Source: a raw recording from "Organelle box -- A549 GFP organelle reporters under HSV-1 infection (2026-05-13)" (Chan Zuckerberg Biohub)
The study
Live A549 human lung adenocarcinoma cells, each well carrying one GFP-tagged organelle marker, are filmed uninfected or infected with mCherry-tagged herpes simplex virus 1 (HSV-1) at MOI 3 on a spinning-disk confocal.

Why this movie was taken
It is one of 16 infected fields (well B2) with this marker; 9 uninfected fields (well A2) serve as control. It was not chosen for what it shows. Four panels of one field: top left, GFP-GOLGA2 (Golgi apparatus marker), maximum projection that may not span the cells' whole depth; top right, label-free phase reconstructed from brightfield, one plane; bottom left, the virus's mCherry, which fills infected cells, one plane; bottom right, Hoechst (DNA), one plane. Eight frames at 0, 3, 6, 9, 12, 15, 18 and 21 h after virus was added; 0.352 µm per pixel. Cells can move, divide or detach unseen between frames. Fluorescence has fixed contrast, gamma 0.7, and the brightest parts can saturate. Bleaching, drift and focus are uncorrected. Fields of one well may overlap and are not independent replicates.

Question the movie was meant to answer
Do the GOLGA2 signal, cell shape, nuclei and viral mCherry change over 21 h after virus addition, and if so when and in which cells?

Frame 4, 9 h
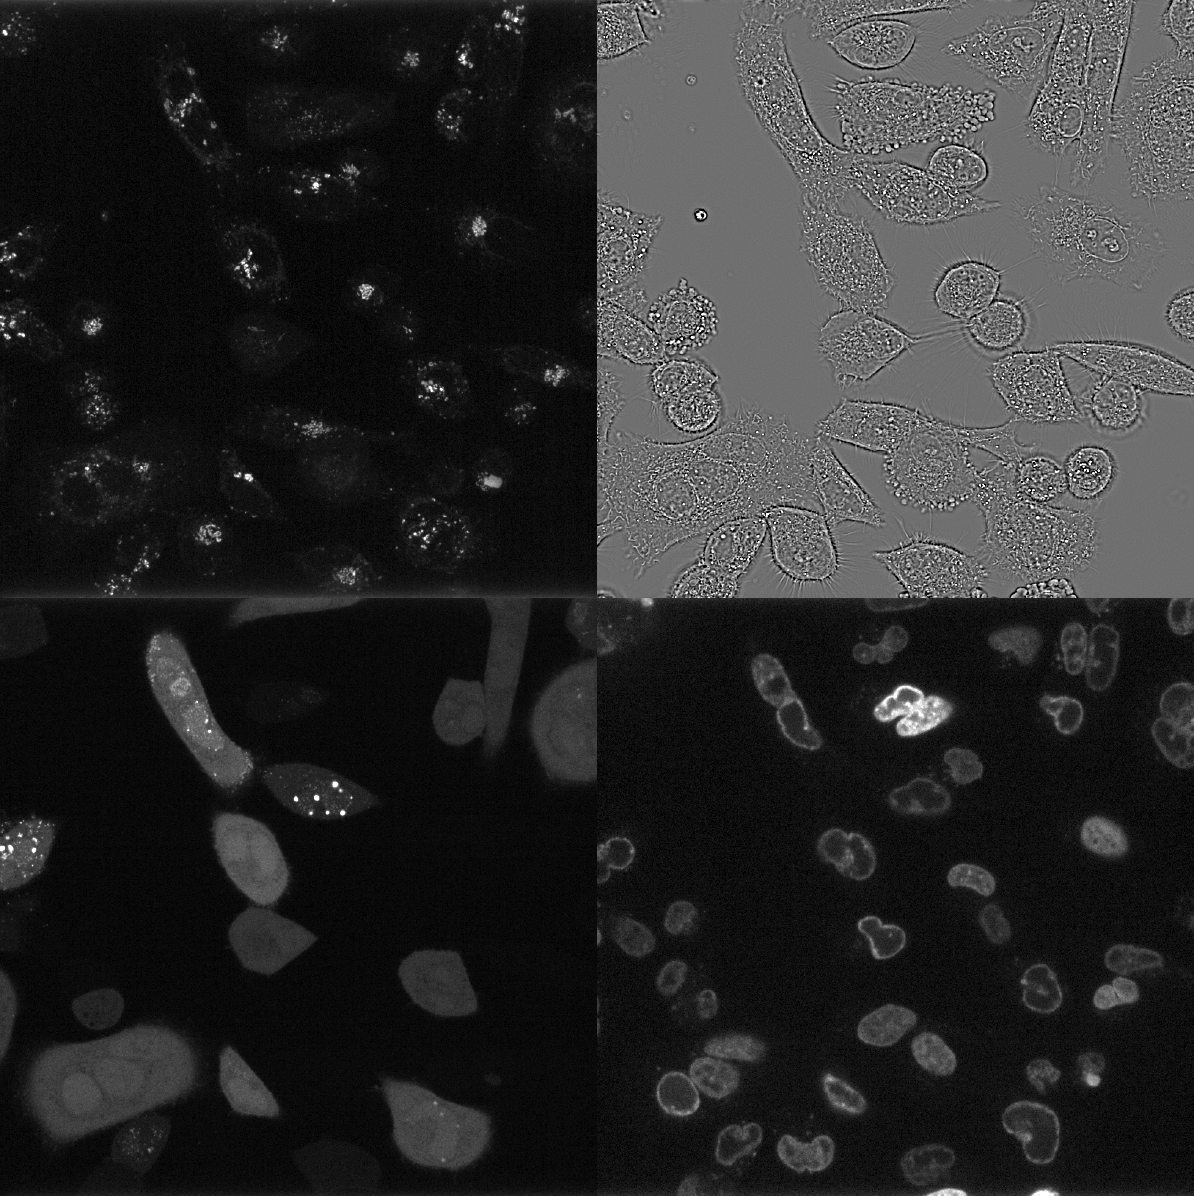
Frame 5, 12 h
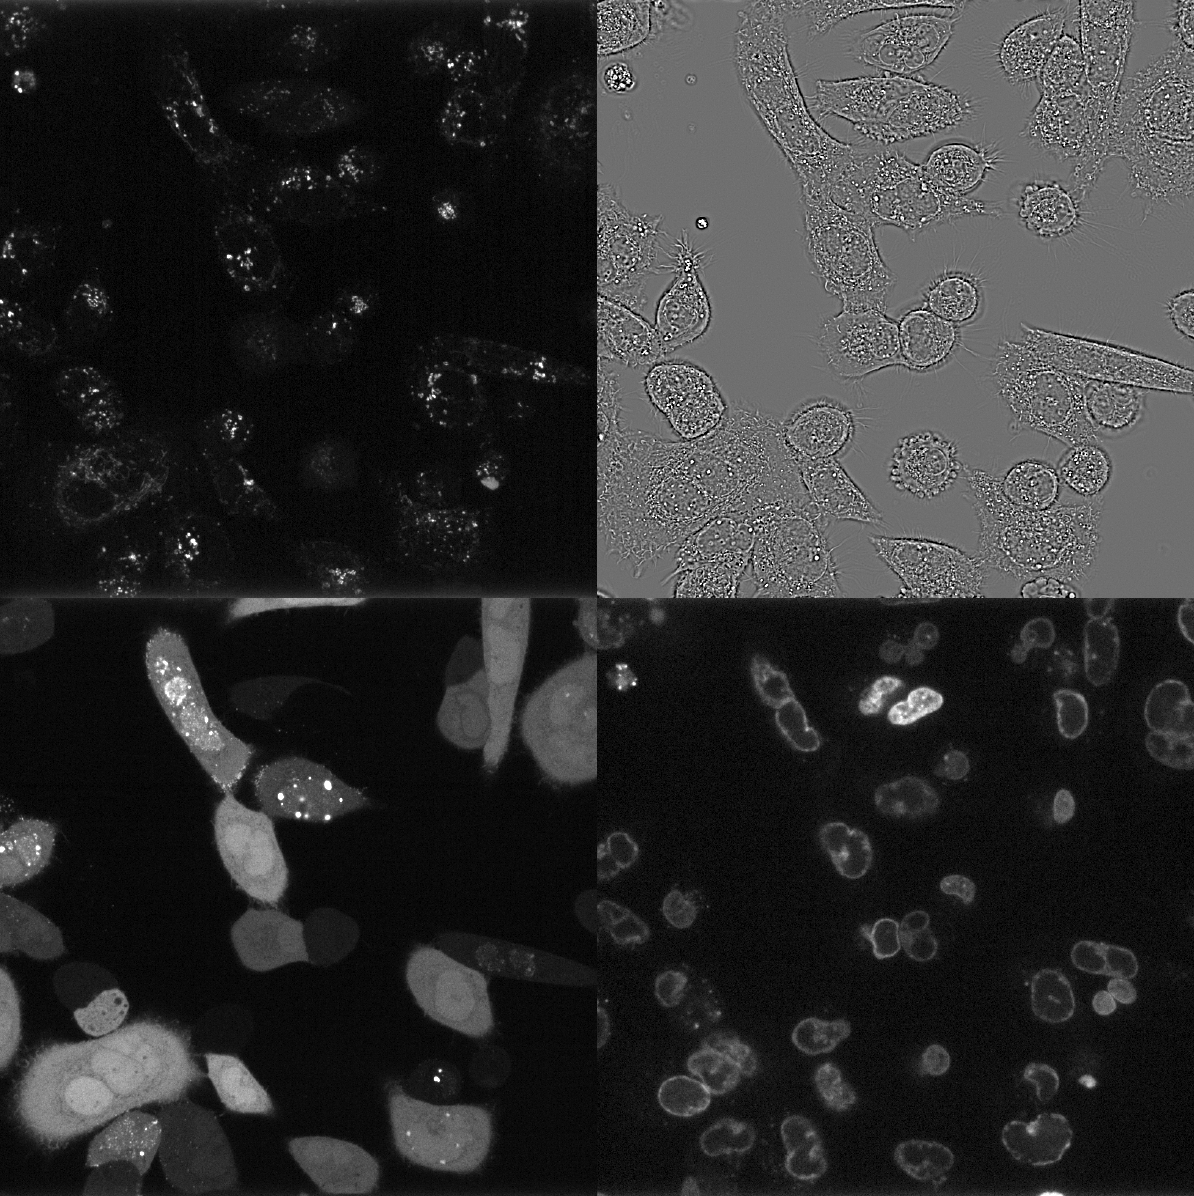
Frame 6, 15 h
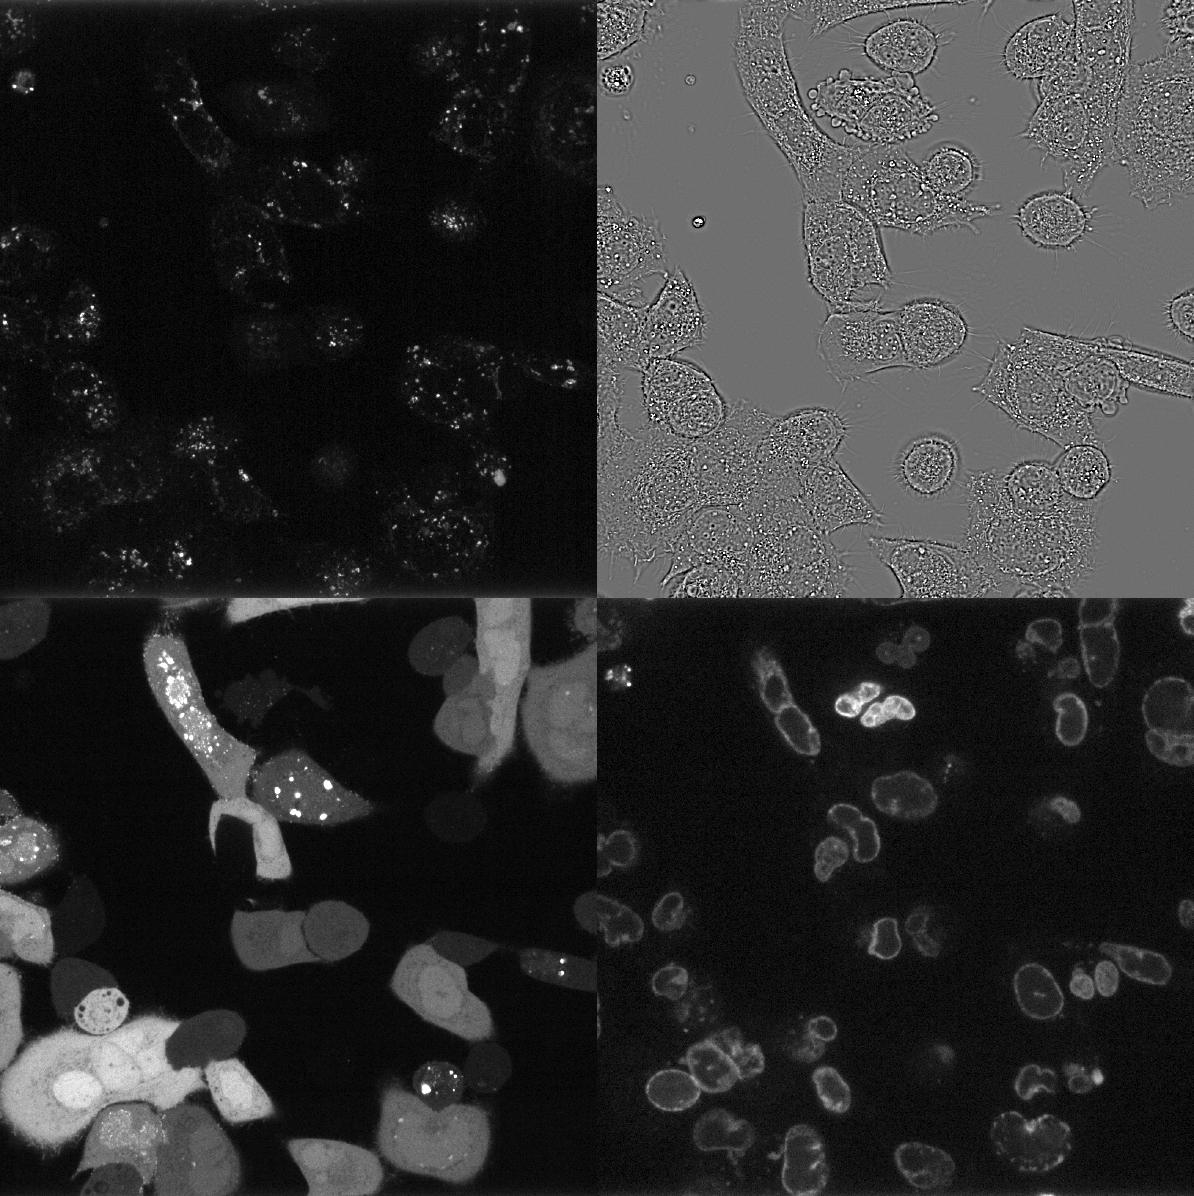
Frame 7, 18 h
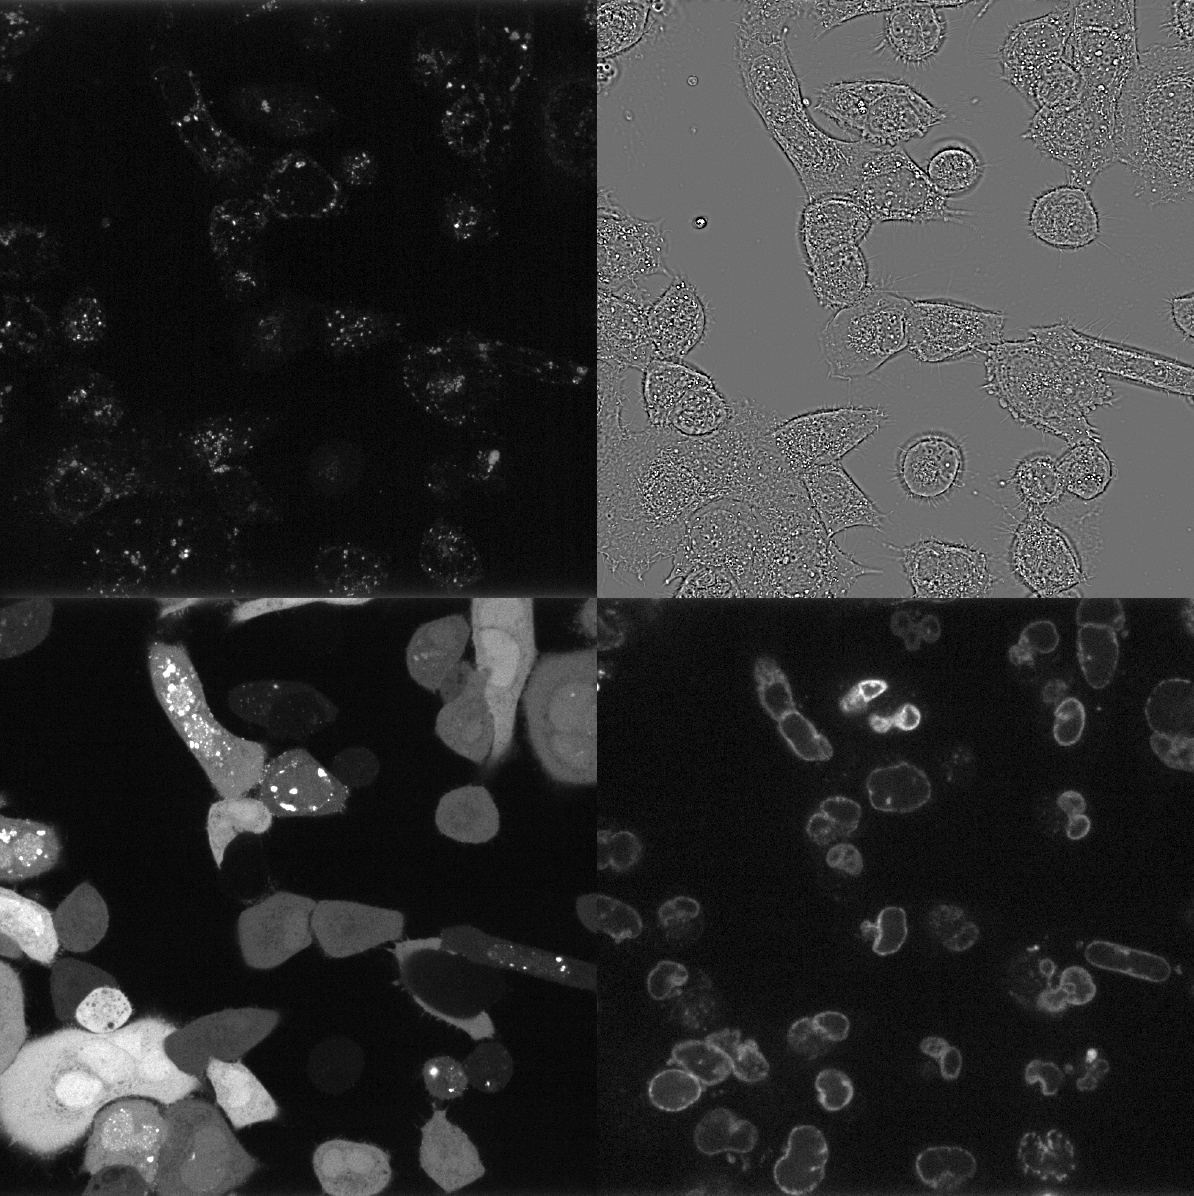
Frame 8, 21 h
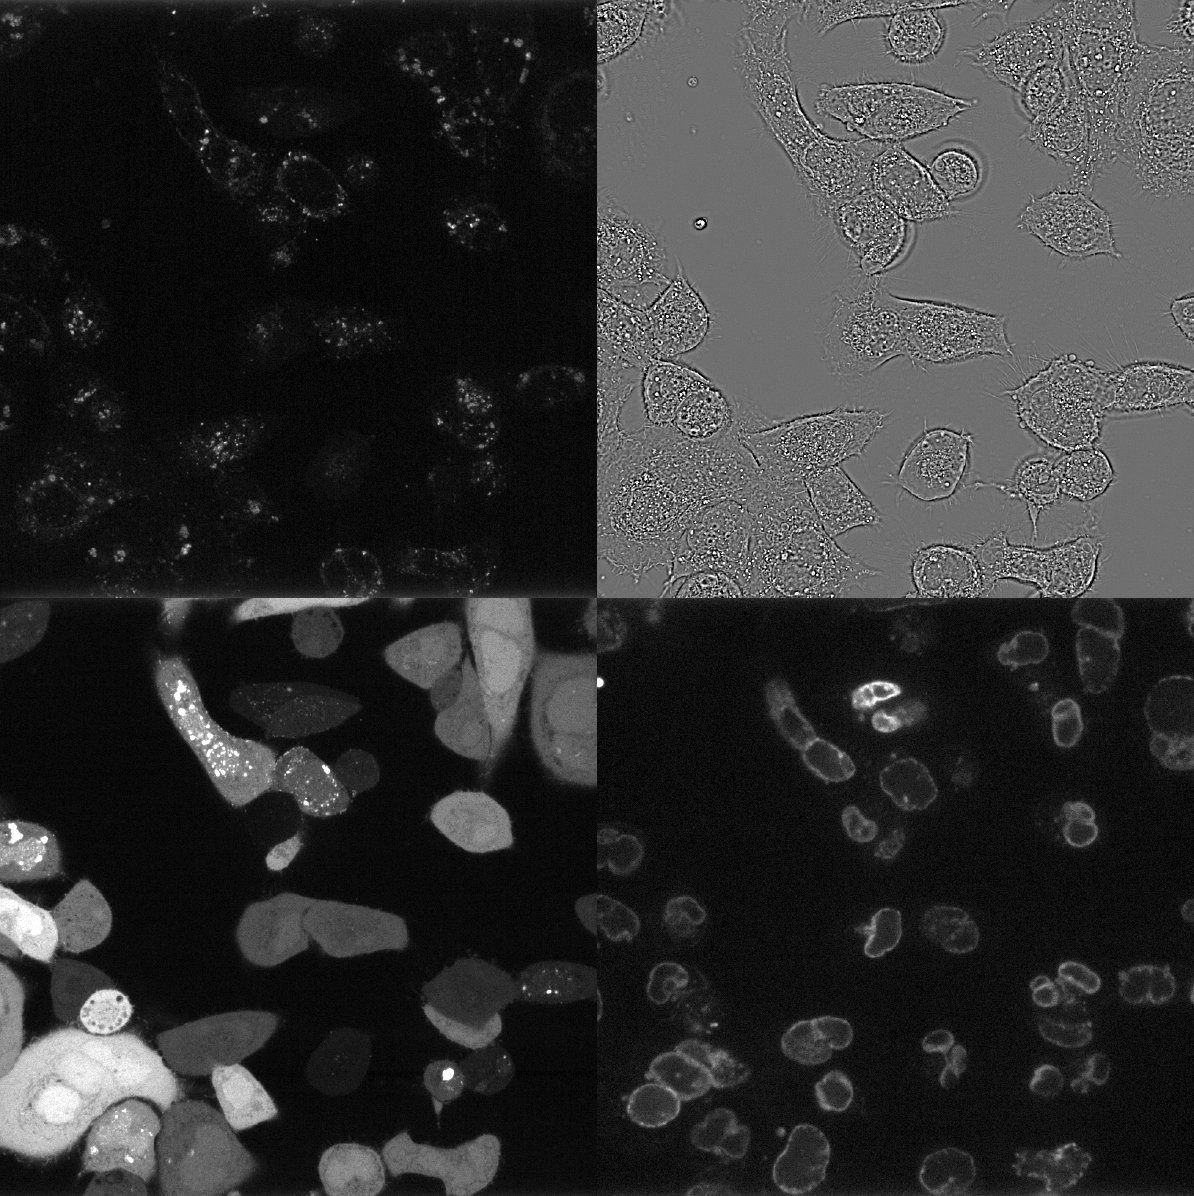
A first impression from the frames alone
Nuclei that appear to share one cytoplasm hold unequal mCherry. Seen: from 12 h one round nucleus in this cell is clearly brighter in mCherry than its companions, and the difference persists to 21 h although the surrounding cytoplasm looks continuous. Already at 9 h one hollow nucleus was richer than the two more evenly stained ones. Established: a freely diffusing protein in shared cytoplasm should reach similar levels in equivalent nuclei. Inference: the nuclei probably differ in replication compartment volume, permeability or retention, so infection stage may stay nucleus-autonomous after fusion. Alternatively the brightest nucleus belongs to an unfused overlapping cell, or simply fills more of the optical section.

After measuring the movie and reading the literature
A fused herpes-infected cell keeps one more advanced nucleus
In one herpes-infected cell that apparently formed by fusion of three, the nucleus that already looked remodelled by the virus stayed slightly richer in red viral marker than the nearest newcomer (about 6-11%), but the cause is untested and may be partly optical.

The tests that would settle the cause come first: z-stacks to correct for nuclear thickness and photobleaching to measure exchange. Neither can be run; the record says mCherry is a single slice. A population test of hollowness against nuclear mCherry was run and kept too few nuclei (2, 2 and 5) to say anything. Repeat of the full pattern: none shown, so this is one cell.

What is seen: in that cell the round left nucleus (A) holds more mCherry than its neighbour (B) in 5 of 5 frames, by 11, 10, 11, 8 and 6% on a linear scale. The last value is a lower bound, with 9% of A's pixels saturated.

At 6 h there were three separate cells. Only the left one had mCherry, and its nucleus was already hollow (rim/centre 2.27 against 1.05 and 0.70). At 9 h a single mCherry body five times the donor's area replaced it. Along its cytoplasm the largest step was 17% at 9 h and 12% at 12 h, against 41-130% at three real cell edges. Fusion is the simplest inference; the event itself fell between frames. A is probably the donor nucleus. B hollowed out only by 15 h (1.01, 1.09, 1.72). A head start is enough to explain this, because replication compartments form inside nuclei; it does not require lasting autonomy.

What is untested is why A stays richer in mCherry. Chromatin exclusion explains at most about a third of the early gap and none from 15 h, when B has no more central Hoechst than A. B is overlapped by C, so thickness in one plane remains a serious rival, as does true retention. Stage and mCherry also come apart: C matches or exceeds B late although less hollow, and in a B_2_6 pair the more hollow nucleus was brighter in only 1 of 5 frames.

Of 3 other multinucleate cells followed, 1 kept the same brightest nucleus and 2 did not, with some ROIs off-centre; all are from one well.

Processing: mCherry is one plane, not a projection or average, so projection did not create the effect, but sectioning could. Gamma does not create it; saturation flattens the end. The 3 h sampling hides the fusion.

Nearest paper opened is PMC6832731, which describes the hollowing and enlargement of infected nuclei; HSV-1 syncytia are known (PMC5962101). What remains as new is one time-resolved case of nuclei at different stages after fusion, not found in the searches. Verdict: true but modest, with an open cause.

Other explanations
1. Optical: one plane; A is rounder with a sharp rim, B is overlapped by C and may be diluted by cytoplasm. Not excluded; about 40% as main cause of the mCherry excess. Needs z-stacks, which the archive does not have for mCherry. 2. Chromatin exclusion alone: about 20%, evidence against from 15 h. 3. Stage-dependent import, permeability or retention: about 20%; needs photobleaching, not possible here. 4. Slow equilibration: about 10%; the excess narrows (11 to 6%) but saturation contributes, and 12 h is long for a free protein. 5. Unfused overlapping cells: about 8%; path steps of 12-17% against 41-130% at true edges, though a thin gap or a membrane parallel to the plane could be missed. 6. Gamma, saturation or ROI placement: rejected for 9-15 h.

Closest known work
Nearest opened: PMC6832731 (passages): HSV-1 replication compartments expand, chromatin moves to the nuclear edge and nuclei enlarge over hours; same hollowing, no nuclei compared within a fused cell in the passages read. PMC12262588 (passages): HSV-1 raises nuclear volume and nuclear particle mobility; no syncytia in the passages read. PMC5962101 (passages): HSV-1 syncytia counted by nuclei at fixed times, fusion described as rare in HSV-1 infections; no staging of nuclei seen. Not opened: PMC4431828 (VZV protein transfer), PMC7733460 and PMC8865844 (nuclei differing in a shared cytoplasm). Left as new: one time-resolved case of a leading donor nucleus and later-hollowing recruited nuclei; older syncytium literature may be outside this search.

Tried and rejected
Against the reading: (a) chromatin exclusion fails from 15 h; (b) hollowness does not predict brightness in the B_2_6 pair, where the right nucleus had the higher rim/centre in 5 of 5 frames but was brighter in 1 of 5; (c) in the main cell at 18-21 h B is about as hollow as A yet dimmer, so chromatin stage and mCherry come apart; (d) C equals or exceeds B in mCherry at 18-21 h although less hollow; (e) an automated test of nuclear mCherry against hollowness kept only 2, 2 and 5 nuclei at 9, 12 and 15 h: uninformative (at 15 h rho for hollowness -0.3, p 0.62; for central Hoechst -0.9, p 0.04, n=5). Nucleus identity by Hoechst brightness is ambiguous: the middle nucleus was brightest at 6 h, the right one at 9 h, so B and C could be swapped; A is unaffected. Discarded: misplaced ROIs in a check, remeasured; the donor ROI of a check at 6 h (rim/centre 0.77), remeasured in a check (2.27); the profile of a check that crossed A.

